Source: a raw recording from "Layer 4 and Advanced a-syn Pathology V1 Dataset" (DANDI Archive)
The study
Alpha-synuclein preformed fibrils, which seed Lewy-like aggregates, were injected into mouse primary visual cortex (V1). Neuronal calcium was then imaged there in vivo, in layer 4 at 3-6 months after injection and, in another mouse line, at an advanced stage of pathology.

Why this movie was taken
It is one of many recordings collected to follow V1 activity, and was not chosen for what it shows. It is a visual stimulation run (labelled DG, read as drifting gratings) in a live Scnn1a-Cre:GCaMP8s mouse, 3 months after injection; whether it received fibrils or was a control is not stated. Two-photon imaging shows GCaMP8s, mainly in layer 4 excitatory neurons, which brightens when they fire and does not label aggregates. Left: fluorescence. Right: dF/F against each pixel's 30th percentile in this clip, 0% (black) to +147% (white); fine speckle is noise and embossed edges are tissue motion. Raw rate 10 Hz, 4 frames averaged, so 0.4 s per movie frame; the 59.6 s clip is an excerpt (raw frames 89-688 of 1500). Frames were rigidly aligned and smoothed. Stimulus times are not stored and the scale is not recorded.

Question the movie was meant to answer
Which labelled cells, if any, change in fluorescence during the visual stimulation run, when, and are any changes shared between cells?

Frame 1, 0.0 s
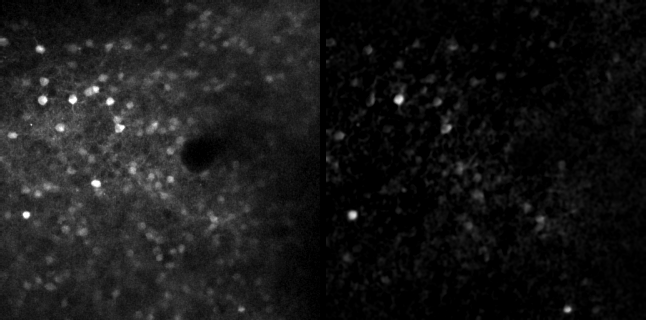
Excitatory neurons of layer 4, the main thalamic input layer of primary visual cortex, are being watched at work in a living mouse. In healthy cortex, thalamic axons carry retinal signals to these cells, local excitation amplifies them, and inhibitory interneurons (unlabelled here) keep firing sparse. Many V1 neurons prefer particular grating orientations or directions, so each stimulus should recruit only a subset. Spikes open voltage-gated calcium channels, and GCaMP8s brightens as it binds the incoming calcium. The wider study asks whether seeded alpha-synuclein pathology alters this activity, but this animal's treatment is unknown and aggregates are invisible here.

At the start, the population is mostly quiet, with a sparse set already active. Three well-separated somata stand far above their own baselines, one with a short process, probably a proximal dendrite, also raised; several others are weakly elevated. Because the clip begins mid-recording, these transients may have started earlier, and one frame cannot separate visual drive from spontaneous firing. Several neurons with bright resting fluorescence show little dF/F, so their brightness probably reflects indicator level or sustained calcium rather than a new burst. The dark, cell-free gap among the somata is probably a blood vessel, whose lumen lacks indicator and whose blood absorbs light.

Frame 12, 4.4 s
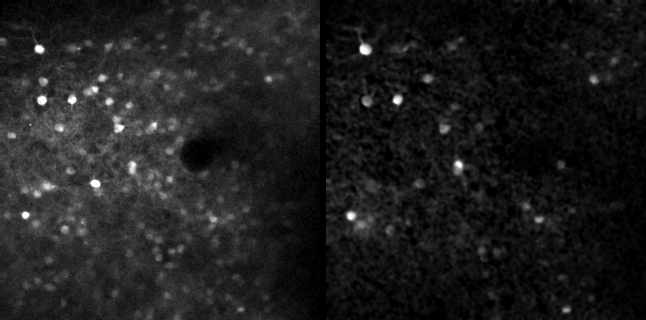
Activity is passing among a sparse set of neurons, with staggered onsets rather than one population-wide burst. The strongest new response is abrupt: a soma near the upper-left edge of the field, quiet through 3.6 s, is already about 90% above baseline at 4.0 s and higher by 4.4 s, with its thin branching processes also raised. A spike burst probably drove this, with back-propagating action potentials opening calcium channels in the dendrites.

Other cells joined earlier. A neuron beside the vessel region built up from about 1.6 s, dipped, then brightened again as signal shifted to its upper part, perhaps a second, overlapping cell. Two more, one of them far across the field, rose by about 2.4 s and stayed up. Two of the initially active somata remain high; because GCaMP8s typically decays within about a second, they probably kept firing. The third has weakened slightly. One very bright soma rises from 2.0 s to roughly 60% above baseline. A crescent on it at 2.4–2.8 s could be displacement, but its body stays raised in the frames that follow, so it probably fired moderately too. Without stimulus times, gratings and spontaneous firing remain equally plausible drivers.

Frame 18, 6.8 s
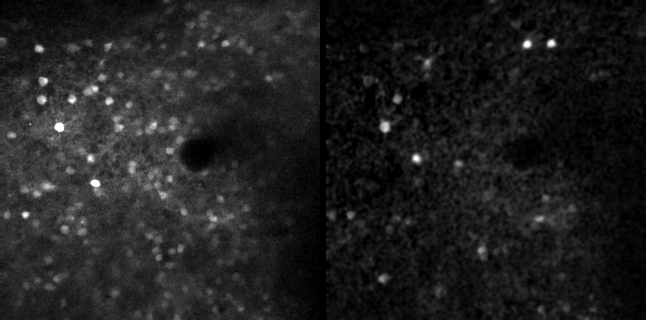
Activity has passed from one sparse group of neurons to another. The earlier group fades: the upper-left soma declines over about 2 s to near baseline, and its processes fade into the noise sooner, perhaps because thin dendrites, with more membrane per volume, clear calcium faster. The lower-left soma and the cell beside the vessel region also weaken, while the persistently active soma starts falling only after about 5.6 s, so firing probably stopped or slowed at different times.

Meanwhile, one upper-edge neuron rises from 5.6 s. Its neighbour and two distant neurons on the left follow from about 6.0 s, and all four are high by 6.8 s. Their build-up over several frames suggests repeated spiking. This loosely shared onset among separated cells could reflect common thalamic drive, such as a new grating recruiting a differently tuned subset, but spontaneous co-activity fits too. Diffuse signal at lower right has risen weakly, perhaps from neuropil.

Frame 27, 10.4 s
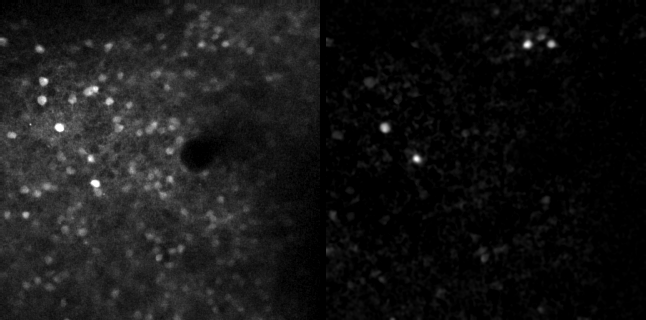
The four neurons recruited together have kept firing for more than 3 s, far longer than GCaMP8s typically takes to decay, so this is sustained spiking rather than one burst. A multi-second grating or a prolonged spontaneous active state could both hold them up. They are not locked together, though: the larger left-hand soma climbs further to a plateau at about 8.0–9.6 s and has clearly dropped by 10.4 s. Its neighbour and the left-hand member of the upper-edge pair hold near their peaks until about 10.0 s, while the right-hand member has been easing down since 6.8 s. Input strength, local recurrent excitation or adaptation probably differs between them.

Around them, the weaker participants drop out: the left-hand soma still raised at 6.8 s fades first, and the lower-left one is gone by the end. A soma below the vessel region rises modestly, peaks near 8.8 s, then fades.

The diffuse signal, broadly raised by about 10–18% from 7.2 to 10.0 s, collapses within one frame to baseline at 10.4 s. The tissue blurs clearly only at 8.4 s and keeps its fine structure through the collapse, so falling neuropil activity explains it better than lost focus.

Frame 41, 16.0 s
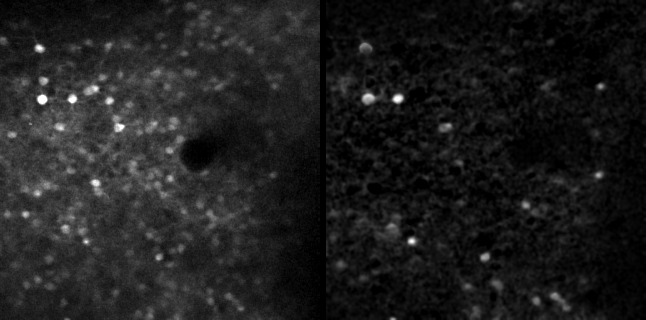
Activity has been handed to another sparse subset. The four sustained neurons wind down together: all have weakened by 11.2 s and are low by 12.4–13.2 s, including the upper-edge pair that had outlasted its partner on the left. As they fall, a neuron in the upper-left cluster rises from 10.8 s, its short process also raised, and stays high through 16.0 s. It is the same soma that was active from the start until about 6 s, so one neuron joins two otherwise different groups. Its neighbour, also active in the first seconds, joins weakly, dips at 13.2 s, then strengthens from 13.6 s. Their overlapping but unequal courses suggest partly shared input rather than lockstep firing. A change of grating could produce this turnover, but so could a spontaneous shift between ensembles.

A wider recruitment starts by about 14.4 s: a small lower-left cell, a triangular soma left of the vessel and scattered cells near the lower and right edges brighten. The upper-left soma that burst at 4.4 s also rises across its body by 16.0 s, to about half above baseline. Diffuse signal climbs at the same time from a trough near 13.5 s, possibly neuropil input, so the weakest rises may owe something to this field-wide change.

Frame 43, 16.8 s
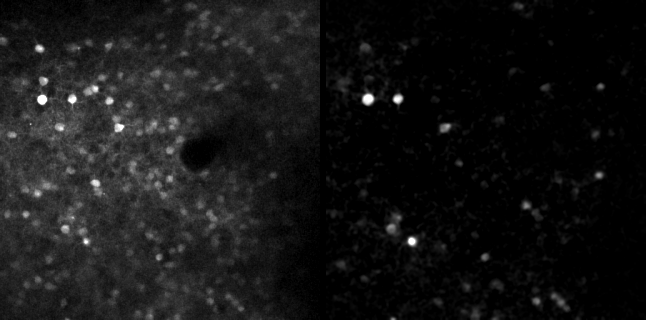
The newly recruited neurons keep firing while the haze around them collapses. By 16.8 s the diffuse signal has dropped to near baseline across the field, yet the upper-left pair stays strongly raised: its left-hand member has brightened, and a short process, probably a proximal dendrite, stands out below the other. The triangular soma holds steady, and the small lower-left cell strengthens, with two weaker cells beside it still up. Several right-side and lower-right cells also remain raised, so their responses do not depend on the haze and are probably real calcium signals, more secure than they looked at 16.0 s.

Not every cell follows. A soma near the lower edge fades, as does the upper-left soma, which was raised across its whole body at 16.0–16.4 s and so probably fired only briefly. The tissue's fine structure stays equally crisp as the haze falls, so a quieting of neuropil activity is a likelier cause than a return to focus, although a brightness change cannot be excluded. The shared somatic activity still fits either a grating or a spontaneous ensemble.

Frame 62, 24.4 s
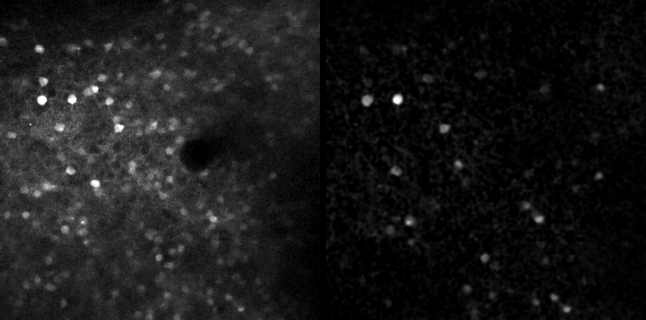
The ensemble recruited around 15-17 s outlasts the earlier groups: several members are still raised at 24.4 s, which points to continued spiking. Its members fire on separate courses. The right-hand cell of the upper-left pair stays strongly active, while its partner drops by 17.2 s, sags to a trough near 21.2 s, recovers at 22.0-23.6 s, then falls again. The small lower-left cell holds until about 20 s and then declines to near baseline, so its drive has probably waned.

By 18.8-19.2 s, a lower-central soma, a cell left of the vessel and one near the lower edge have strengthened together, suggesting a brief shared input; all three later weaken. Haze returns then too, but these compact signals outlast it. The whole field dims by about 10% or more around 17.2-18.0 s and again near 21.2 s, cells and background together, so part of the partner's trough and of the rise at 19 s may be shared with that change.

Between two neighbours below and right of the vessel, dominance passes from one to the other. Two left-side cells emerge late, one in the middle from 23.2 s, the other lower down from 23.6 s. This piecemeal turnover suggests differing inputs or adaptation, and does not distinguish gratings from spontaneous activity.

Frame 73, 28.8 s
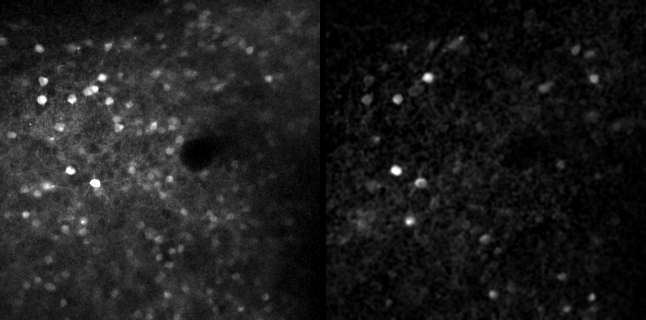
The active ensemble reorganises within about 2 s, again with no population-wide burst. Right-side and lower-right members of the previous group fade by about 26 s as others join. A soma just above the upper-left pair, barely raised at 24.4 s, is strongly active by 25.2 s and stays up through 28.8 s, so it is probably firing repeatedly. A far-right soma and lower-edge cells rise from about 25–26.4 s. Several recruits, including the soma above the pair, the far-right soma and the very bright soma, were also active in the first 5 s, so part of that early group seems to return, as a repeated stimulus or a recurring spontaneous ensemble would produce.

Within the pair, the left-hand cell peaks near 26.4 s while its partner declines, then fades as the partner partly recovers, so nearby cells follow different drives. The mid-left soma builds slowly, then jumps by 27.6 s. Its very bright neighbour shows only a rim at 26.0 s, which could be displacement, but its persistent signal and raised processes at 26.4 and 28.8 s favour real calcium entry. One lower-left cell strengthens late, while two neighbours drop out after 26.4 s. The triangular soma and the cell left of the vessel fade.

These rises overlap across distant cells, but staggered onsets leave common visual drive unproven.

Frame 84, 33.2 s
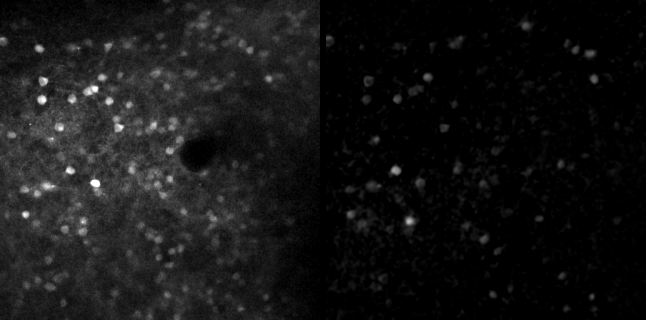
Two neighbouring groups of neurons follow opposite courses before activity subsides. The left-hand member of the upper-left pair, only weakly raised at 28.8 s, fires again: it rises by 30.4 s, peaks near 31.2 s and is weak by 33.2 s. A soma near the upper-left edge, the one that burst at 4.4 s, joins it briefly at 31.2-31.6 s with a process raised. Tissue moved around 31.2 s, but both signals persist in the steadier 31.6 s frame, favouring real spiking.

As these two peak, the mid-left soma and the strong lower-left cell sag, then both rebound by 32.4 s, perhaps reflecting a shared pause in drive or competition through inhibition. The triangular soma is raised again from about 29.6 s, then fades.

By 33.2 s most responders and the background have dropped together while the tissue keeps its fine structure. Somatic and neuropil activity may therefore have quieted at once, though a small brightness change could add to it. A few upper-right somata emerge or persist regardless, so activity has not stopped.

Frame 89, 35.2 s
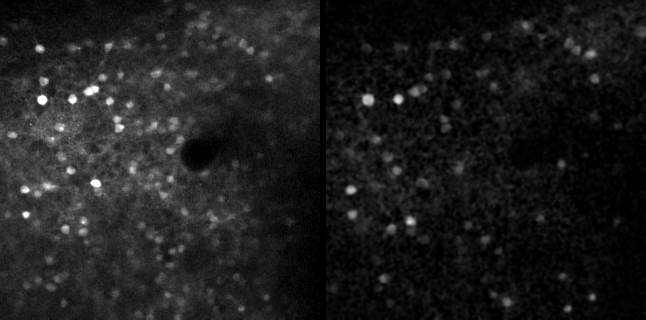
A new subset takes over from the quiet at 33.2 s, and most of it switches on before the background recovers, so these rises are probably real firing. In the upper-left pair, the right-hand neuron jumps within one frame, by 33.6 s, and stays strongly raised, which suggests a burst followed by continued spiking. Its partner builds more slowly and is still climbing at 35.2 s, while two touching somata beside the pair join more weakly. Two cells near the left edge strengthen over the same second or so, and two near the lower edge emerge more gradually. Such a loosely shared onset in separated cells fits a common input, visual or spontaneous, with cells integrating it differently.

Neurons already active diverge: the mid-left soma fades gradually, while the strong lower-left cell holds almost level at about 80–100% above baseline, so it probably keeps spiking as drive shifts around it.

Embossed edges at 34.8 s show slight movement. The widespread haze at 35.2 s comes without loss of fine structure, so neuropil activity is its likelier source; the weak late rises remain uncertain.

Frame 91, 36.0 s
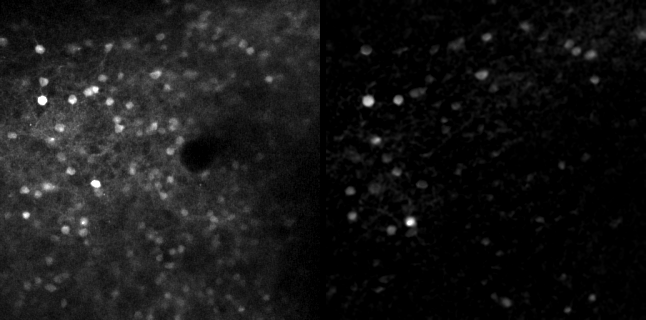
Firing is concentrating in fewer neurons as the broad background falls away. In the upper-left pair, the left-hand neuron overtakes its partner: it keeps strengthening to about 35.6 s and stays high, while the right-hand one declines from its early burst. Such offset courses suggest that neighbours receive different input or adapt at different rates. The strong lower-left cell, level until now, brightens and is the most intense there by 36.0 s; faint processes nearby could be its dendrites. A cell below the upper-left pair rises by 35.6 s with a process briefly raised, and its soma stays up, favouring real calcium entry.

Two upper-field somata also strengthen by 36.0 s, while the touching pair, one left-edge cell and a lower-edge cell fade. The haze drops mostly within one frame, and the tissue's fine structure does not sharpen as it goes, so quieting neuropil fits better than a return to focus. The rim on the very bright mid-left neighbour at 35.6 s is probably displacement. This remains partial turnover, not a shared burst.

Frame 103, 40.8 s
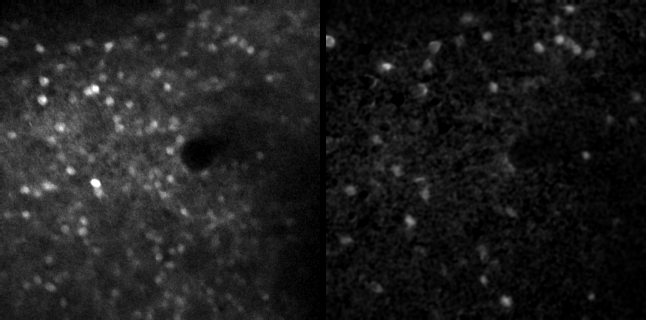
Firing hands over again, from the upper-left pair to neurons peaking in sequence. Both members of the pair drop sharply by 36.8 s and are almost gone by 38.4 s, a fall fast enough to suggest their spiking had largely stopped. The cell below them strengthens by 37.6 s with a process raised and stays high through 39.2 s; the mid-left soma peaks alongside it at 37.6–38.4 s but fades sooner. Far from both, one upper-edge soma and one upper-right soma peak together at 38.4 s, then weaken. This brief overlap could reflect common input, but their differing rises and decays argue against lockstep drive. The strong lower-left cell outlasts these changes, declining only slowly, so it probably kept firing.

A compact cell above the former pair becomes active by 40.0 s, and a lower-edge soma builds gradually. More upper-right cells brighten by 40.8 s, but background texture and rims increase too, so tissue displacement or focus makes these weaker late rises uncertain.

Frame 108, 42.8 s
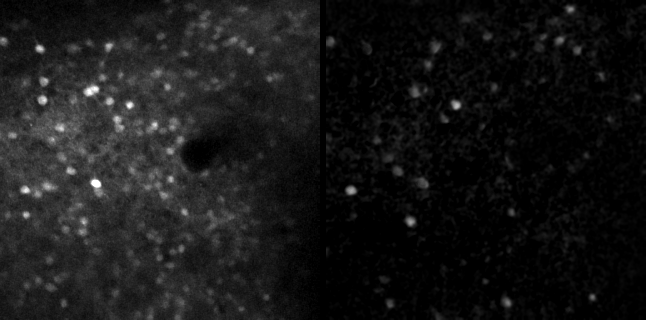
Firing passes to another small group of neurons as several earlier responders wind down. The clearest recruit is a soma in the upper-left quadrant: weak at 41.2 s, it builds to a peak near 42.0 s and is still well raised, though falling, at 42.8 s, suggesting repeated spiking over about a second. A touching neighbour joins weakly. A left-edge cell strengthens over the same period, and a small lower-edge cell emerges from 41.6 s, so the overlap spans distant neurons and could reflect shared input.

Other cells are out of step. The strong lower-left cell fires harder again, peaking at 41.2–41.6 s, then partly declines; the mid-left soma rises with it but fades sooner. The compact cell above the former pair is gone by 42.0 s, and most upper-right cells fade, although two remain raised.

The rims on the very bright soma and on an upper-left soma around 42.0 s probably reflect displacement. Background signal then falls by 42.4 s while the new responders persist, supporting real calcium entry.

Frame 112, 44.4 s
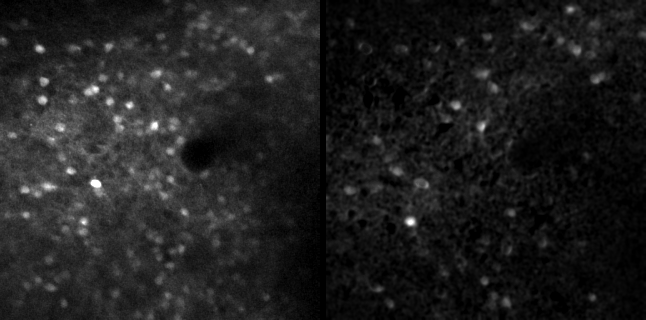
Firing shifts toward neurons nearer the vessel while the last group winds down unevenly. Two upper-central neighbours rise from about 43.2 s and stay up, and an upper-right soma follows from about 43.6 s. A soma up and to the left of the vessel is weak at 43.6 s, rises at 44.0 s and is strong by 44.4 s, where its resting-frame fluorescence also brightens clearly, so a spike burst probably began here. These stepped onsets, spread over about a second, could reflect shared input integrated at different rates.

The strong lower-left cell fires harder again from 43.6 s. The left-edge cell that had overlapped with it instead falls from about 43.6 s, suggesting their drives have separated. The upper-left-quadrant soma recruited earlier dips to a low at 43.6 s and then strengthens again by 44.4 s, so its firing probably resumes rather than fading out.

Background rises as well, but below-baseline patches and a rim on the very bright soma indicate tissue displacement, so the weaker late signals are uncertain.

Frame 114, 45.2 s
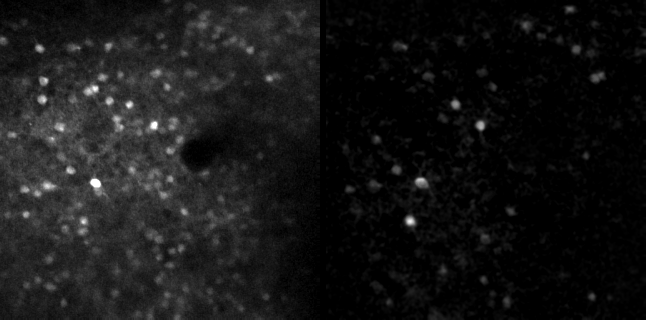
Firing concentrates in a few strongly driven neurons as the weaker participants drop out. The very bright soma, raised only around its rim at 44.4 s, brightens across its body by 44.8 s and further by 45.2 s. Thin processes above it and toward its lower right are raised too, so calcium is probably entering soma and dendrites during a spike burst. The rim I attributed to displacement at 44.4 s may therefore have been partly the start of this response, although the stronger upper edge still suggests some movement.

The soma up and to the left of the vessel stays strong, with a process now clear below it, which confirms its burst. The upper-left-quadrant soma and the strong lower-left cell also hold, so they probably keep spiking. The two upper-central neighbours instead fade steadily, suggesting their drive was brief.

The background falls by 44.8 s and is back to baseline by 45.2 s, with no gain in fine structure that would mark a return to focus. Neuropil quieting is the likelier cause, and the compact signals survive it.

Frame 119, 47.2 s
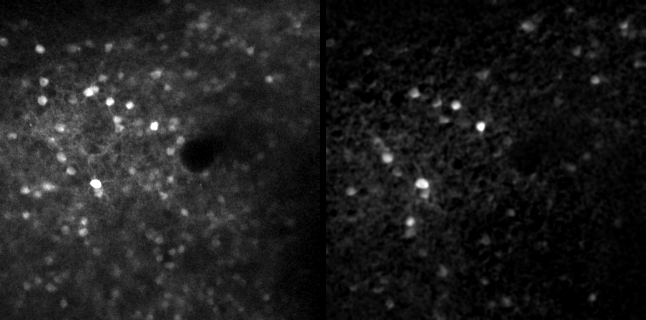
Two modes of firing now run side by side: a few neurons keep spiking while others switch on or burst briefly. The soma up and to the left of the vessel strengthens by 46.0 s and stays very high, the upper-left-quadrant soma holds, and the very bright soma becomes raised across its whole body. The strong lower-left cell instead sags until 46.8 s, then partly recovers.

The upper-left soma that burst at 4.4 s rises again to about half above baseline at 46.0 s, with a thin process also brighter, and is gone by 47.2 s. Such a short transient suggests a modest burst that quickly stopped. As it fades, a soma above and left of the very bright one jumps within one frame at 46.8 s to about 110% above baseline, its likely dendrite raised, and holds that level at 47.2 s, so it probably continues to spike.

Cells just below the very bright and lower-left somata emerge together from 46.4 s. Shared input is possible, but embossed texture and dark patches show tissue displacement, which also leaves the weak upper-left rises uncertain.

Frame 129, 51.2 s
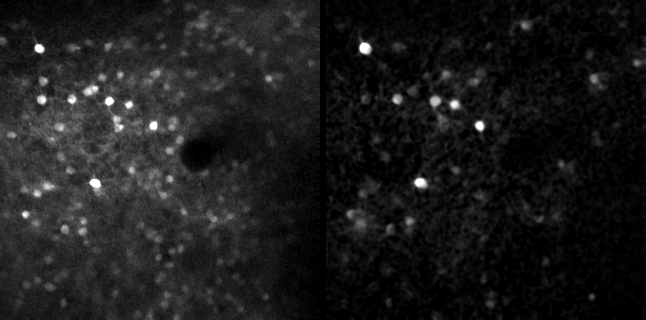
A few neurons switch into intense, sustained firing while the briefly active cells around them fall silent. The upper-left soma that burst at 46.0 s fires again: it is about 100% above baseline with its thin process raised by 49.2 s, and its whole body is at or beyond the top of the measured range from 49.6 to 51.2 s, so this response is longer and stronger than that earlier burst. The very bright soma intensifies by 49.2 s, with several radiating dendrites raised. These fade by about 50.4 s while the soma stays high, consistent with faster calcium clearance in thin processes.

The soma above and left of it peaks at 48.0 s after more than a second of activity, then has dropped to about a third above baseline by 49.2 s. The cell just below the very bright one fades with it, and the strong lower-left cell declines after 49.2 s.

From 50.0 s, two upper-left somata strengthen beside the persistently active upper-left-quadrant cell, perhaps sharing input. The leftmost is the right-hand member of the former pair, active again after some 13 s of silence. Rims at 49.2 and 50.4 s show movement, but these somata remain raised at 51.2 s, favouring real firing.

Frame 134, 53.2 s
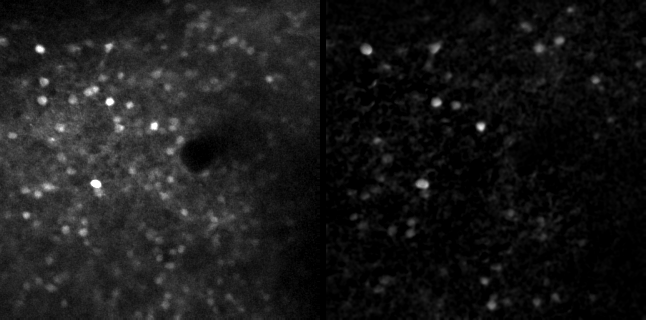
The intensely active group winds down as a new, scattered subset switches on. The upper-left soma stays near its peak until about 52.4 s, then drops, its thin process fading by then. The very bright soma weakens over the same interval, and the lower-left cells sink toward baseline. Spiking has probably slowed rather than stopped in the strongest cells, since both remain raised, as does the soma up and to the left of the vessel. Among the three upper-left neighbours, the left one is almost silent by 52.8 s and the right one fades steadily, while the middle one peaks at 52.0–52.4 s and outlasts both.

By 52.8 s an upper-edge soma rises with its descending process, probably a dendrite, alongside two upper-right cells; several lower-edge cells strengthen too. This near-synchronous recruitment could reflect a new grating or a spontaneous ensemble shift. The soma above and left of the very bright one, active around 47–48 s, flickers up at 52.4 s only briefly. Background falls at 53.2 s, so a brightness change may slightly exaggerate the decline, but the new responders survive it.

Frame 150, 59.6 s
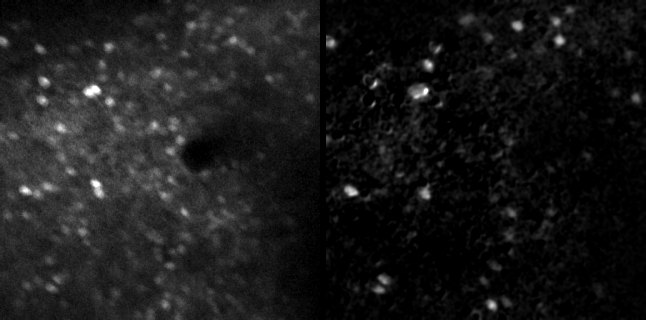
Sparse firing passes to one last scattered ensemble, which stays active to the end. The previous responders, including the upper-left soma, the very bright soma and the cell up and left of the vessel, sink to near baseline by 55.2-57.6 s.

As they fade, one of the upper-right somata recruited around 52.8 s climbs steadily, and a compact cell below the upper-edge soma brightens from 54.0–54.4 s; both are very strong by 56.4 s. A left-side cell starts by 54.8 s, the neuron just under the very bright soma by 56.4 s, and two touching upper-left somata by 57.6 s. Many of these neurons, including the compact cell, the upper-edge and upper-right somata and the cell under the very bright soma, were also raised together around 40–41 s, so this ensemble partly repeats an earlier one.

Most members persist for 2-3 s or longer, suggesting sustained spiking under loosely shared drive, perhaps a grating. At 59.6 s, blurring and rims indicate displacement, so apparent dimming is uncertain.

Across the minute, partly overlapping ensembles replaced one another without a population-wide burst; without stimulus times, visual tuning and any effect of alpha-synuclein remain unresolved.

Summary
Layer 4 excitatory neurons in V1 receive thalamic input and amplify it through local excitation, while inhibition normally keeps firing sparse. When they spike, calcium enters and GCaMP8s brightens. Over this minute, small, scattered groups of neurons took turns being active. At most about a third of 105 responsive somata were more than 30% above baseline at once. Four separated neurons rose from 5.6-6.8 s, stayed high for more than 3 s and wound down by about 12-13 s. A group built from about 14 s, with an upper-left pair and distant lower-left and right-side cells, and several fired on toward 24 s. It reorganised at about 25-26 s, when part of the set active in the first 5 s returned. The pair fired strongly again at 33.6-36 s with a partly different set. From 44 s a few neurons became intense, including the very bright soma and one beside the vessel region, and an upper-left soma was at its strongest from 49.6 to 52.4 s. A final ensemble built from about 52.8 s, lasted to the end and shared many cells with a weaker group at 40-41 s. Sustained plateaus probably reflect continued spiking, because GCaMP8s usually decays within about a second. A field-wide haze also rose and fell by roughly 10%, mostly without loss of fine structure, so it is probably neuropil activity more than displacement; clear blurring occurs at 8.4 and 59.6 s.

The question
The movie answers this partly. Many compact somata clearly change: the upper-left pair at 16.8 and 35.2 s, the lower-left and very bright somata at 45.2 s, and the touching upper-left somata and upper-right cells at 57.6 s. Changes are partly shared: distant cells overlap at 6.8, 16.8, 35.2 and 56.4 s, but with staggered onsets and unequal decays, and pairs of cells are on average almost uncorrelated (mean r about 0.05). A second stimulation run from this mouse at 3 months looks similar (0.08). In a spontaneous run from it at 6 months nearly all somata and the background rise together (0.76), so a population-wide event would have shown; age and imaging conditions differ, so the contrast is not evidence about stimulation or disease. Weak rises at 16.0, 35.2 and 44.4 s are insecure because the whole field brightened, and blurring limits 59.6 s. Without stimulus times, the movie cannot show which changes are visual or orientation-tuned. Without treatment identity, it says nothing about alpha-synuclein.

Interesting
1. Ensembles partly recur. The group at 25.6-35 s resembles that of the first 5 s, and the final group resembles that at 40-41 s, both beyond what shuffled timing gives. Repeated gratings or a returning spontaneous ensemble would both fit. The resemblance is fairly secure, but slow shifts in depth could add weak members. Stimulus times and a longer recording would test this.

2. The upper-left neighbours repeatedly fire in the same period but trade dominance (16.8, 26.4, 33.6-36 s). They may share input but differ in tuning or adaptation. I am confident of the offset courses, but not of the cause. Some neurons hold multi-second plateaus while others burst briefly, and the upper-left soma does both (brief at 46.0 s, sustained at 49.6-52.4 s), so drive or network state may set duration. Stimulus-aligned tuning curves, neuropil subtraction and running and pupil tracking would help.

3. The very bright soma responds moderately at 2-6 s and 26-31 s, then strongly from 44.8 s with its processes raised, which fade before the soma. High resting fluorescence therefore did not abolish its responses; it could reflect high indicator expression or raised resting calcium. The strong response is fairly secure, the explanation a guess. Calcium-lifetime imaging, expression measurement and later aggregate staining could separate these.

